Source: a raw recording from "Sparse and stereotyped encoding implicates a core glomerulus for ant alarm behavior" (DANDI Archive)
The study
The authors image odour-evoked calcium signals in the antennal lobe, the brain's first smell centre, of living clonal raider ants (Ooceraea biroi), and ask how alarm pheromones are represented across glomeruli and how alike this is between individuals.

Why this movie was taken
It is one of many recordings in which ants received an alarm pheromone, a general odorant or paraffin oil (negative control). Here a worker 97-104 days into adulthood received the alarm pheromone 4-methyl-3-heptanol (3%) from 2.3 to 7.3 s. Olfactory sensory neurons express GCaMP6s (brighter when calcium rises); their axons end in the glomeruli. Right antennal lobe, two-photon; up is lateral, right is anterior, though the picture may be rotated or mirrored. Left panel: fluorescence, dim planes brightened. Right panel: largest rise over the first two volumes (black 0% or less, white +150%); falls are not shown, and movement or depth drift can cause speckle, patches or bright edges. Each frame is a maximum projection of 8 of 33 planes, 35-140 µm deep, so depth is lost. Sideways shifts were corrected per plane; bleaching was not. 40 frames, about 1.2 s apart, 0-47.18 s; 0.385 µm per pixel. Not chosen for its content; may be uneventful.

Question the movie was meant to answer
Does fluorescence in the antennal lobe change around the odour, and if so where, when and for how long?

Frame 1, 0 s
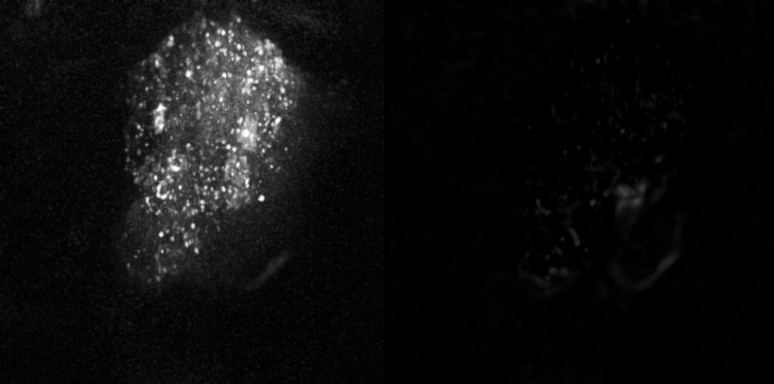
The ant's antennal lobe is the relay where odour information enters the brain. Olfactory sensory neurons in the antenna send axons here, and work in insects shows that neurons sharing a receptor generally converge on the same glomerulus; the clonal raider ant has roughly 500 of these. When odorant opens the receptor channels, spikes travel to the axon terminals, calcium enters through voltage-gated channels and transmitter is released onto projection neurons and local interneurons. Because only the sensory neurons carry GCaMP6s, the signal reports this input, not the lobe's output. The alarm pheromone 4-methyl-3-heptanol will test which glomeruli its receptors feed, and for how long.

At 0 s no odour has been delivered, and the sensory terminals are at rest. Their basal GCaMP6s fluorescence fills the lobe's neuropil, with individual glomeruli hard to separate in this depth projection. The many bright puncta are possibly swollen terminals or accumulated indicator in this old worker. The rise map is nearly dark, as expected when this volume is half of its own baseline. A faint patch and curved edges toward the medial, anterior side could be slight spontaneous activity, but more probably reflect small tissue movement, since they include the lobe's margin and precede the odour.

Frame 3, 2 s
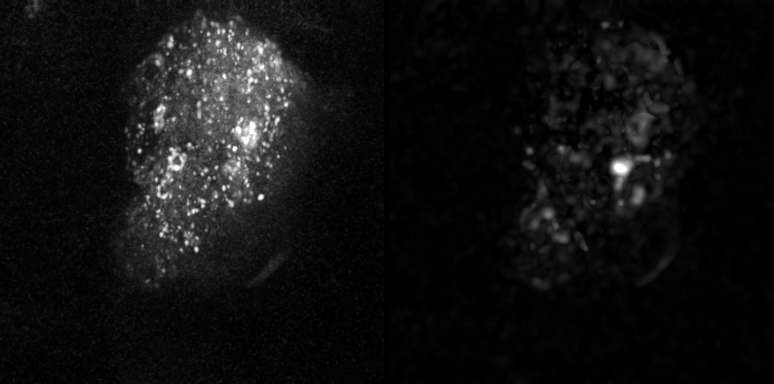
A compact site among the sensory terminals brightens just after odour onset, which may be the first 4-methyl-3-heptanol input but comes very early for it. This third volume starts at about 2.4 s, only 0.1 s after the odour, and the rise map, nearly dark at 1 s, now shows one near-saturated spot about 7 µm across in the middle of the lobe toward its anterior side. A focal rise within one volume would fit axons with one receptor type carrying spikes into a shared glomerulus, where calcium enters their terminals and GCaMP6s brightens. A glomerulus-sized patch just lateral to it rises weakly, and its basal image brightens too.

The odour is not the only possible cause. In another recording of this ant with the same odour and dose, the same site stayed weak during the odour and brightened only afterwards, so spontaneous firing is a serious alternative. The brightest spot has no equally obvious counterpart in the fluorescence image. Fainter patches appear across the lobe, the medial-anterior margin shows again, and puncta change their appearance, so the tissue probably shifted in depth. Those weak, scattered rises are not good evidence of broad activation. A response that persists while the odour is on would strengthen the case for the focal spot.

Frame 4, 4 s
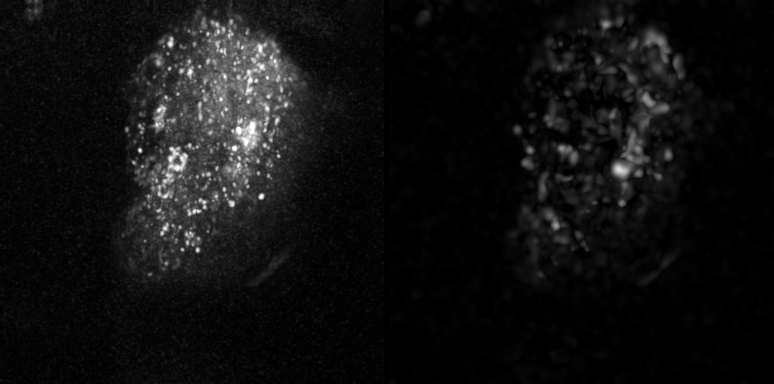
The focal spot is already weakening, though the odour stays on until 7.3 s, so any sensory input reaching it is not being held at its first strength. In this volume, from about 3.6 s, the same compact spot is still the strongest rise but is no longer near saturation. Its fixed place fits calcium in one glomerulus's sensory terminals, but a small structure slipping between sampled depths would also stay in place. The fall could reflect receptor adaptation or, as in other insects, GABA from local interneurons limiting calcium entry at the terminals. A brief burst is also possible, because GCaMP6s decays slowly enough to carry signal into the next volume.

Tissue movement remains a rival explanation. The weak patch lateral to the spot has broken into streaks, the small one on its anterior-medial side has faded, and speckle and curved edges have grown across the lobe, especially at its lateral-anterior margin. This looks like puncta shifting, not recruitment of more glomeruli, and a depth shift alone could dim the spot. The lateral patch now looks less convincing as a second response.

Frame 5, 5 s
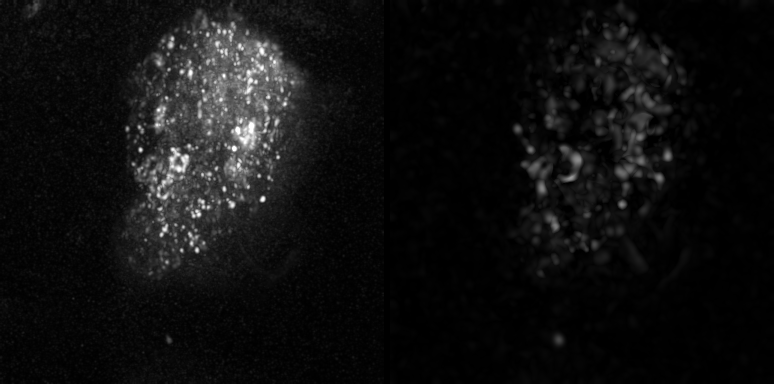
The calcium signal in the focal spot has nearly gone, about 2 s before the odour ends. In this volume, from about 4.7 s, only a weak blob remains at that site, no brighter than its neighbours. If the spot was a glomerulus, its sensory terminals probably received a brief burst of spikes near odour onset and then cleared their calcium, with GCaMP6s decaying over the next two volumes. Adaptation or presynaptic inhibition could have ended the burst, but the movie cannot separate them.

Movement is still a serious alternative, because a depth shift could also remove the spot. The strand outside the lobe fades and a dot appears beyond its medial end, so the brain did move in this step. A crescent hugs one side of the ring of bright puncta on the lobe's posterior-medial side, and the ring itself looks sharper. That one-sided rise fits displaced tissue better than a newly activated glomerulus. The remaining rises are weak and scattered, so no sustained response is evident.

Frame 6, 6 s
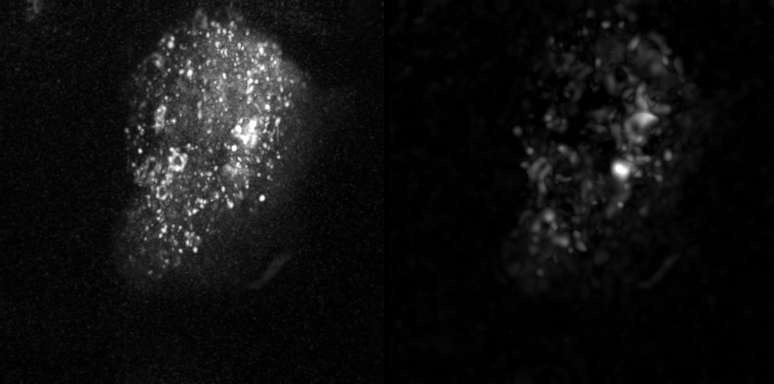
The focal site brightens again while the odour is still on, but it does so as the brain returns to much the same depth as at 2.4 and 3.6 s. In this volume, from about 6 s, the rise map shows the same small site near saturation, standing well above the surrounding speckle. A second burst of spikes in its sensory terminals would fit continuing 4-methyl-3-heptanol, but repetition alone does not show that the odour drives it. The glomerulus-sized patch lateral to it has brightened too, so my doubt about a second responding glomerulus has weakened.

The earlier single-burst explanation, ended by adaptation or inhibition, now looks doubtful. The strand outside the lobe has been clear in all three volumes with a bright spot and faint in the one without it, so a glomerulus with steadily raised calcium may have slipped between sampled depths at 5 s and returned. The crescent beside the punctate ring has also broken up. The lateral patch has an uneven, sharp edge, so part of its rise may also be displacement.

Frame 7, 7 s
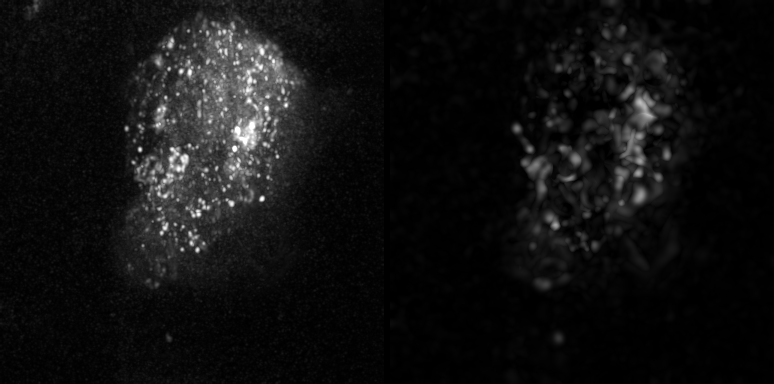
The focal spot has lost its signal again just as the odour ends, more likely because the tissue moved than because sensory input stopped cleanly. In this volume, from about 7.3 s, only a faint blob remains where the rise was near saturation one volume earlier. Calcium clearance could produce much of this fall, since GCaMP6s signals in neurons of transgenic mice halve in roughly 0.4-0.7 s (PMC4177405), though the rate in ant terminals is not known. The brain also visibly shifted: the curved strand outside the lobe has vanished, the posterior-medial punctate ring has broken into a cluster, and streaky rises have spread across the lobe.

The on-off pattern since 2 s therefore fits a small structure moving in and out of the sampled planes, without excluding short bursts. The lateral patch persists and extends laterally, so calcium may remain raised in that glomerulus's terminals, but its sharp edges still suggest displacement.

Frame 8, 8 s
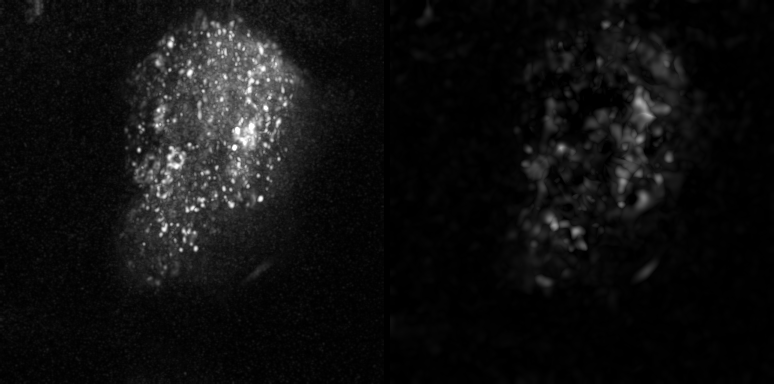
The lateral patch keeps its rise just after the odour ends, whereas the focal spot has not recovered. In this volume, from about 8.5 s, the patch keeps nearly the same place, shape and strength while many neighbouring speckles and streaks have faded or rearranged. Calcium may remain raised in its sensory terminals through slow GCaMP6s decay or lingering 4-methyl-3-heptanol. Its sharp corners, and the crescent that also persists medial to it, still allow a lasting displacement instead. In another recording of this ant with the same odour and dose the corresponding site hardly rose, which makes a pheromone response there doubtful.

The brain seems to have moved partly back: the posterior-medial puncta form a clear ring again, and a short piece of the strand outside the lobe has reappeared. If movement alone switched the focal spot on and off, it might have returned too. Its absence slightly weakens my movement-only reading at 7 s and leaves room for real calcium decline, but the depth match is incomplete.

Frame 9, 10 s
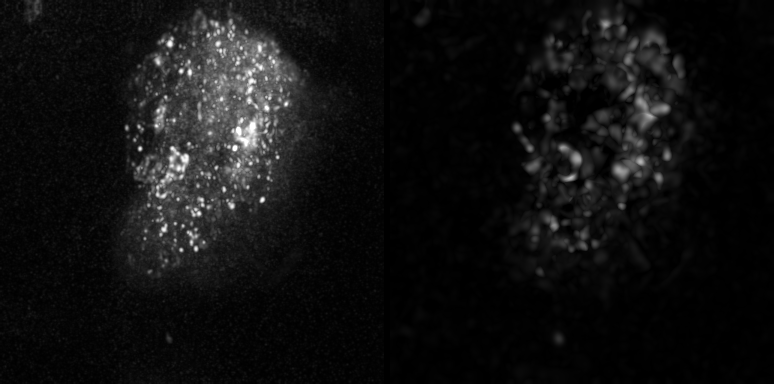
The lateral patch has not dimmed about 2.4 s after odour offset, so it shows no sign yet of odour-driven calcium clearing from its sensory terminals. In this volume, from about 9.7 s, the patch keeps its place, angular outline and strength, and its anterior part is slightly brighter. Lingering 4-methyl-3-heptanol could hold calcium up, but a lasting displacement would look the same. The crescent medial to it, which I used at 8 s as a sign of lasting displacement, has gone, so the two need not share a cause.

The brain has moved again. A crescent has returned along one side of the posterior-medial ring, as at 5 s, while the ring itself has become a cluster, and the strand outside the lobe has vanished as a small dot appears elsewhere outside. Rises scattered along the lateral margin therefore probably reflect shifted puncta. A blob at the focal spot's site has brightened to a moderate level, but amid this shuffling it is weak evidence of renewed sensory input.

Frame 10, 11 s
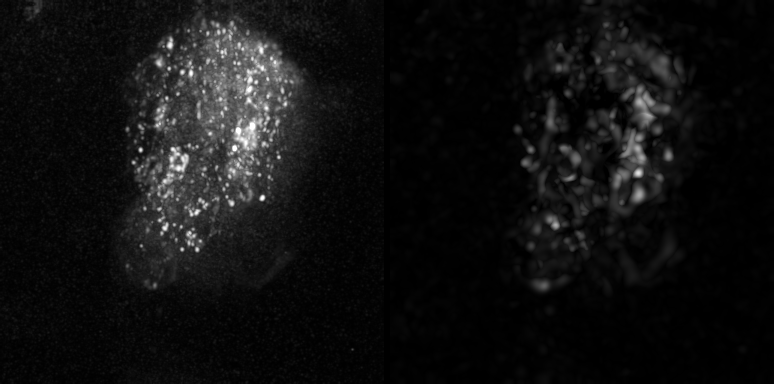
The brain has probably moved in depth again, about 3.6 s after the odour ended, so most new rises need not mean sensory terminals were reactivated. In this volume, from about 10.9 s, the curved strand beyond the medial-anterior margin reappears faintly together with an outline around the lobe's medial end, where dim tissue now enters the sampled planes. Streaks along the anterior side have replaced separate blobs, and the one at the focal site has broken up, so it was not convincing renewed input. A small spot just anterior to that site brightens sharply instead, which fits a different depth coming into view.

The strand was clearer at 6 s, when the focal spot was near saturation, and again at 8 s, when the spot was absent. A missing spot at both 8 and 11 s slightly favours a real calcium decline since then over movement alone, though the depth match is uncertain.

The lateral patch keeps its place, angular shape and strength. Its terminals may still hold raised calcium, but lasting displacement remains possible.

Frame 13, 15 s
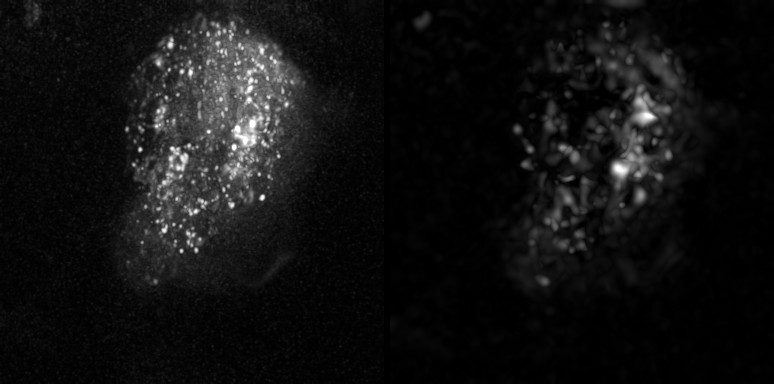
The focal glomerulus, if it is one, has brightened again without new odour, so its signal is not tied simply to 4-methyl-3-heptanol delivery. Starting about 5 s after offset, a compact rise appears at what looks like the old focal site, nears saturation one volume later and remains strong. Its terminals may have received renewed spikes, from spontaneous sensory activity or lingering pheromone. Over the same volumes the crescent beside the posterior-medial ring flares and breaks up while the spot persists, so the two do not share one simple displacement.

Movement could still have returned a bright structure to the sampled planes: tissue beyond the lobe's lateral edge now shows rises, and the strand outside it changes clarity. This recurrence weakens my 11 s argument that the missing spot marked a real calcium decline. The lateral patch persists, brightest along a sharp medial edge, which fits displacement better than an even calcium rise.

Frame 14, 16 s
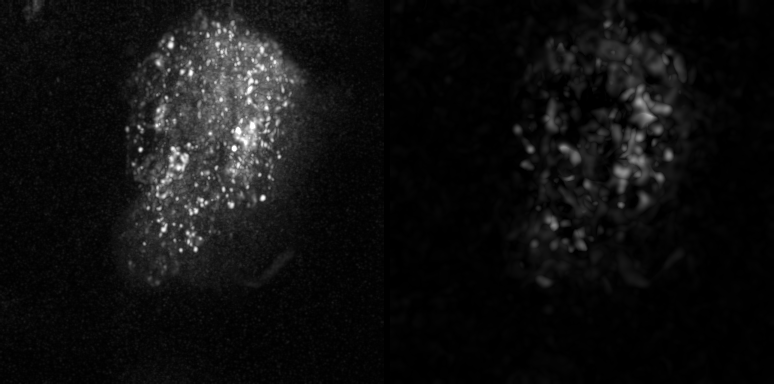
The focal spot and the lateral patch have weakened together, and calcium clearing from their sensory terminals now explains this at least as well as movement. In this volume, from about 15.7 s, the spot falls from near saturation to a moderate, flattened blob with less than half its previous rise. The patch dims by about 40% where it was brightest but keeps its sharp medial edge. Over this step the lobe's puncta hold their pattern better than in most others, and the strand outside the lobe and the broken crescent beside the posterior-medial ring change little. A drop of this size in 1.2 s is within reach of GCaMP6s, whose signals in neurons of transgenic mice halve in roughly 0.4-0.7 s (PMC4177405). A brief spontaneous burst that is now ending is therefore plausible, although the puncta right around the spot are less steady and a small local shift remains possible.

The strand was clear at 6 s with the spot near saturation, and is clear now with the spot dim. Its clarity therefore does not reliably report the spot's depth, which undercuts my 11 s reasoning. With the odour off for over 8 s, nothing here adds evidence of a pheromone response.

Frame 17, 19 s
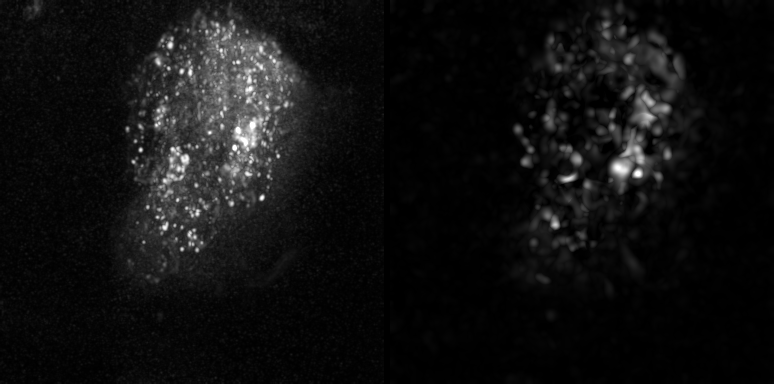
The focal site brightens again more than 10 s after the odour ended, and its sensory terminals may have fired another burst of spikes. The site stays moderate at about 16.9 s, then jumps to near saturation within one volume and holds almost the same shape into the next, from about 19.4 s. The jump coincides with a depth excursion, as the strand outside the lobe sharpens, the dot beyond the medial end vanishes and the crescent beside the posterior-medial ring weakens. From 18.1 to 19.4 s, however, the strand fades and the crescent brightens again while the spot hardly changes. Tissue depth, as these structures report it, therefore does not set the spot's brightness alone. Its smooth, rounded form, with a small bright neighbour on the anterior side, also resembles a filled glomerulus more than the one-sided rims made by displacement.

If the calcium is real, spontaneous firing or lingering 4-methyl-3-heptanol could drive it, and the recurrence makes the earlier odour-time rises less specific. The lateral patch flares at its sharp medial edge and then fades while the focal site rises, so the two do not share one time course.

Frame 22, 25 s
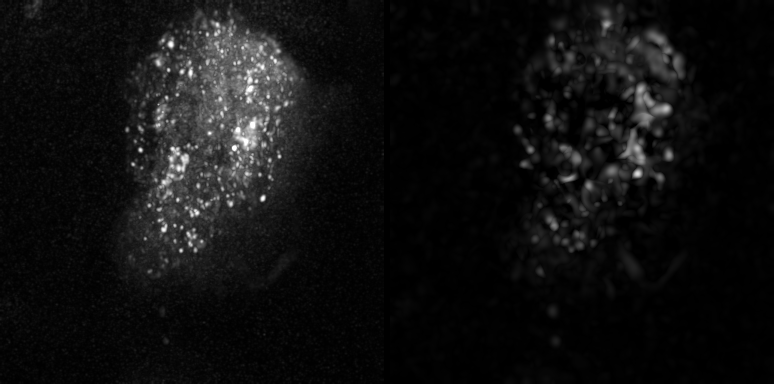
The focal site alternates between strong and weak, and neither tissue movement nor bursts in its sensory axons clearly explains all of it. It reaches saturation at about 20.6 s, halves to a flattened blob one volume later, recovers for two volumes, and has lost three quarters of its rise by 25.4 s. At the first fall the dot beyond the medial end fades, but the crescent beside the posterior-medial ring is unchanged and the strand outside the lobe at most faint. At the second, the dot and the crescent weaken together as the strand returns, so the brain clearly moves then. GCaMP6s signals in neurons of transgenic mice halve in roughly 0.4-0.7 s (PMC4177405), so the first fall could be calcium clearing, whereas the second more probably includes displacement. A glomerulus with steadily raised calcium slipping in and out of view also remains possible.

The small neighbour on its anterior side stays bright, so any shift affects structures unequally. The lateral patch keeps its angular shape about 18 s after the odour ended, which fits lasting displacement better than a lingering 4-methyl-3-heptanol response.

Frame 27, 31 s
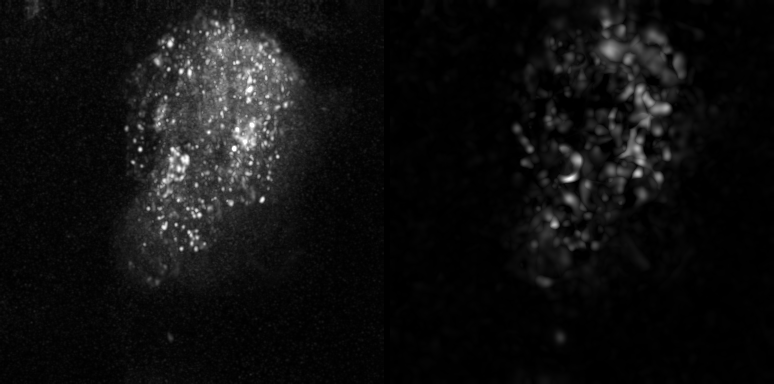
The focal site flashes once more, over 20 s after the odour ended, and the lobe's movement does not fully account for it. It is weak at about 26.6 s, near saturation with a diffuse halo at 27.8 s, and down to about a fifth of that rise by 29 s. Over that fall the strand outside the lobe, the dot beyond its medial end and the crescent beside the posterior-medial ring barely change, so any shift must be local or uneven. A spontaneous burst in the sensory terminals is therefore possible, and GCaMP6s decay could be quick enough for such a fall if the spikes stopped at once. Local displacement stays a strong alternative: puncta around the site rearrange, and the small anterior neighbour behaves oppositely, lost when the spot flares, bright at 29 s and dim again when a moderate blob returns at 30.2 s, as if two depths were trading places.

A rounded rise near the lobe's lateral pole is different: it strengthens from 27.8 s and lasts to 31 s. Sensory terminals there may be spontaneously active, but gradual depth drift would look similar. Starting this late, it is unlikely to be a direct response to 4-methyl-3-heptanol. The original lateral patch changes little.

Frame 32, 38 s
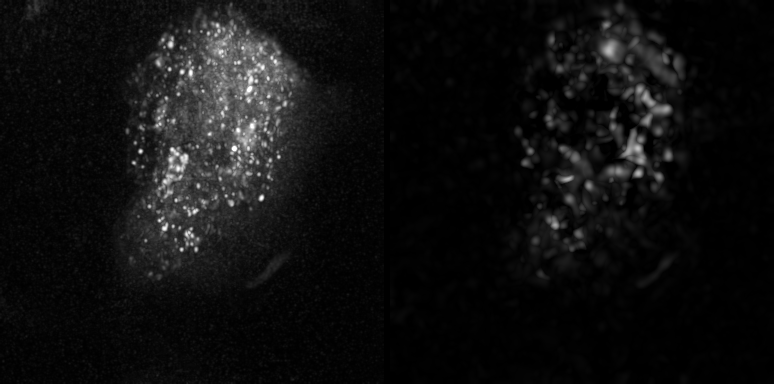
The brain is moving in repeated excursions, and these, rather than sensory spikes, probably drive the focal site now, some 25-30 s after the odour ended. The focal blob and the crescent beside the posterior-medial ring strengthen together at about 32.7 s, collapse at 33.9 s, return strongly at 35.1 s and have weakened again by 37.5 s. The strand outside the lobe appears at exactly the two low points. One shift in depth explains all three better than separate axon groups firing and clearing their calcium within 1.2 s. Muscle contraction or haemolymph pumping could be the cause, but neither is visible. My 31 s argument that any shift must be local therefore looks weaker, at least for this interval.

The rounded rise near the lateral pole stays on through both collapses, now for about 10 s. Sustained spontaneous calcium in those terminals is possible, but slow drift or uneven displacement would also persist. The angular lateral patch barely changes, giving no sign of fading odour-driven calcium.

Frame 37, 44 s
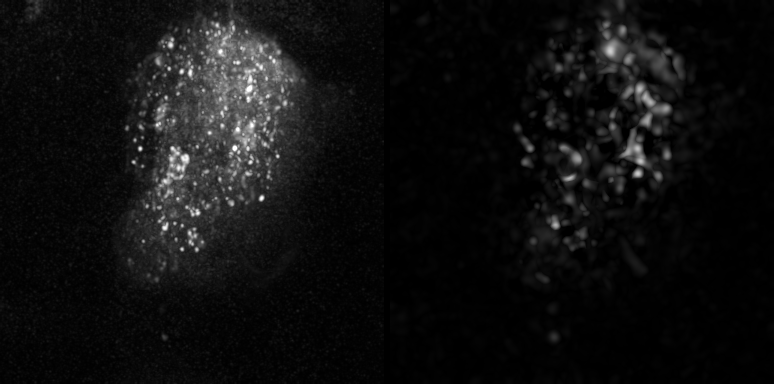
The brain keeps shifting in depth more than 30 s after the odour ended, and nothing in these volumes requires new sensory spikes. Between about 38.7 and 39.9 s the strand outside the lobe disappears, a dot beyond the medial end appears, and the crescent beside the posterior-medial ring flares. These changes share one step and span tissue inside and outside the lobe, so they fit displacement. The crescent then holds for two volumes and fades by 43.6 s.

The focal blob follows a different course: it brightens at 38.7 s while the crescent is absent and the strand clear, dims at 39.9 s, partly recovers, and has almost gone by 43.6 s. My 38 s claim that one shift explains all three was therefore too simple. Uneven tissue movement or weak spontaneous calcium in these terminals could explain the difference.

The rise near the lateral pole and the angular lateral patch persist through the shift. Neither shows a decline that would mark a fading response to 4-methyl-3-heptanol.

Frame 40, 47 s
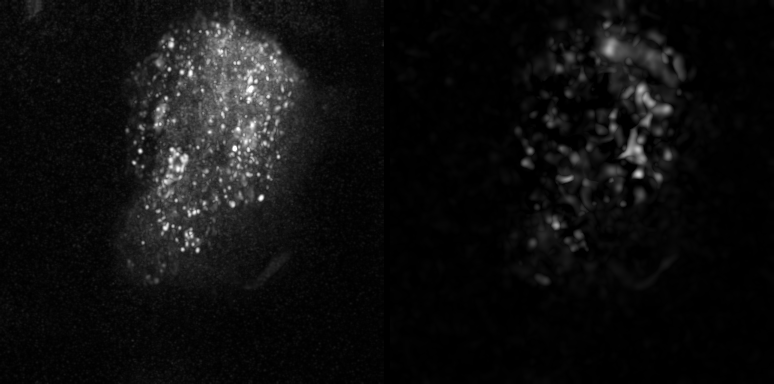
The sensory terminals show no new activity that must be calcium as the recording ends, about 40 s after the odour stopped, while the brain makes one more excursion in depth. The strand outside the lobe returns by 45 s as the dot beyond the medial end vanishes, is clearest at 46 s and weakens by 47 s. The crescent beside the posterior-medial ring fades over the same steps and returns as a thin arc. Only a faint blob appears near the focal site.

The angular lateral patch and the rise near the lateral pole hold through this excursion. For the patch, a lasting displacement from baseline is more likely than pheromone-driven calcium that has not cleared in 40 s; the pole rise began too late to be a direct response.

The focal rise at 2.4 s is well timed for a 4-methyl-3-heptanol response, but its later recurrences without odour argue against one. So does another recording of this ant with the same odour and dose, where the same site stayed weak during the odour and rose strongly about 2-5 s after it. Spontaneous activity or local movement at this site is therefore likelier; more trials and paraffin-oil controls would test that.

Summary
In the ant's antennal lobe, sensory axons carry odour-evoked spikes into glomeruli. Calcium enters their terminals there, brightening GCaMP6s and triggering transmitter release onto the lobe's neurons.

Only two volumes preceded 4-methyl-3-heptanol, and their rise map was nearly dark. At about 2.4 s, just after onset, one compact site about 7 µm across rose near saturation. It weakened at 3.6 s, nearly vanished at 4.7 s, neared saturation again at 6 s, then faded as odour ended. Strong rises recurred at the same site without new odour between about 12 and 35 s.

Meanwhile puncta rearranged and tissue outside the lobe came and went, so the brain was moving in depth. The crescent beside the punctate ring followed that movement closely, but the focal site followed it only partly, so spontaneous calcium may contribute. The 6 s lateral patch differs in shape from the angular rises at 25 and 47 s, which resemble each other and suggest lasting displacement from baseline. A smooth rise near the lateral pole strengthened from 27.8 s and formed an arc by 47 s.

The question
Fluorescence does change around the odour, most clearly at the focal site toward the lobe's anterior side, at 2.4-3.6 s and again at 6 s, but this is probably not a pheromone response. The site goes dark during odour and brightens again at about 12-15, 18-21, 23-24, 28 and 35 s. In another recording of this ant with the same odour and dose, it stayed below about 40% during the odour and exceeded 100% about 5 s after it. By contrast, 48% 4-methyl-3-hexanol in this ant raised whole glomeruli smoothly for more than 10 s, so a strong response is visible with this method. No such response appears here. Response duration therefore cannot be measured. The lateral patch rises at 6 s, but its sharp edges suggest movement, and it hardly rose during or just after the odour in the repeat. Weak responses could be hidden by movement, and inhibition by the map, which omits falls.

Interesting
1. The lobe shifts early: a glomerulus-like basal patch on its medial-anterior side at 0 s is hard to find at 6 s and later. The puncta changed more between the two baseline volumes than in most later steps, so movement began before the odour and need not be an alarm reaction. Longer baselines, muscle recording and paraffin-oil trials would test whether odour adds to it.

2. Bright puncta repeatedly form a ring on the posterior-medial side. They may be sensory terminals around a glomerulus's rim; some glomeruli answering 4-methyl-3-hexanol in this ant also brightened as rings, which supports this. The identity remains a guess. Single-plane stacks with synaptic and glial staining would show what it surrounds; emission spectra would separate GCaMP6s from age pigment.

3. The focal site flashes in several recordings of this ant, with no fixed relation to odour. Sensory neurons of this species fire spontaneously as pupae (PMC13733831); whether adult terminals do so here is open. Falls within 1.2 s do not exclude calcium, since GCaMP6s signals in transgenic mouse neurons halve in about 0.4-0.7 s (PMC4177405). Three-dimensional registration with a calcium-insensitive marker, then silencing the antenna, would separate firing from movement, also for the smooth pole rise that lasts about 20 s.

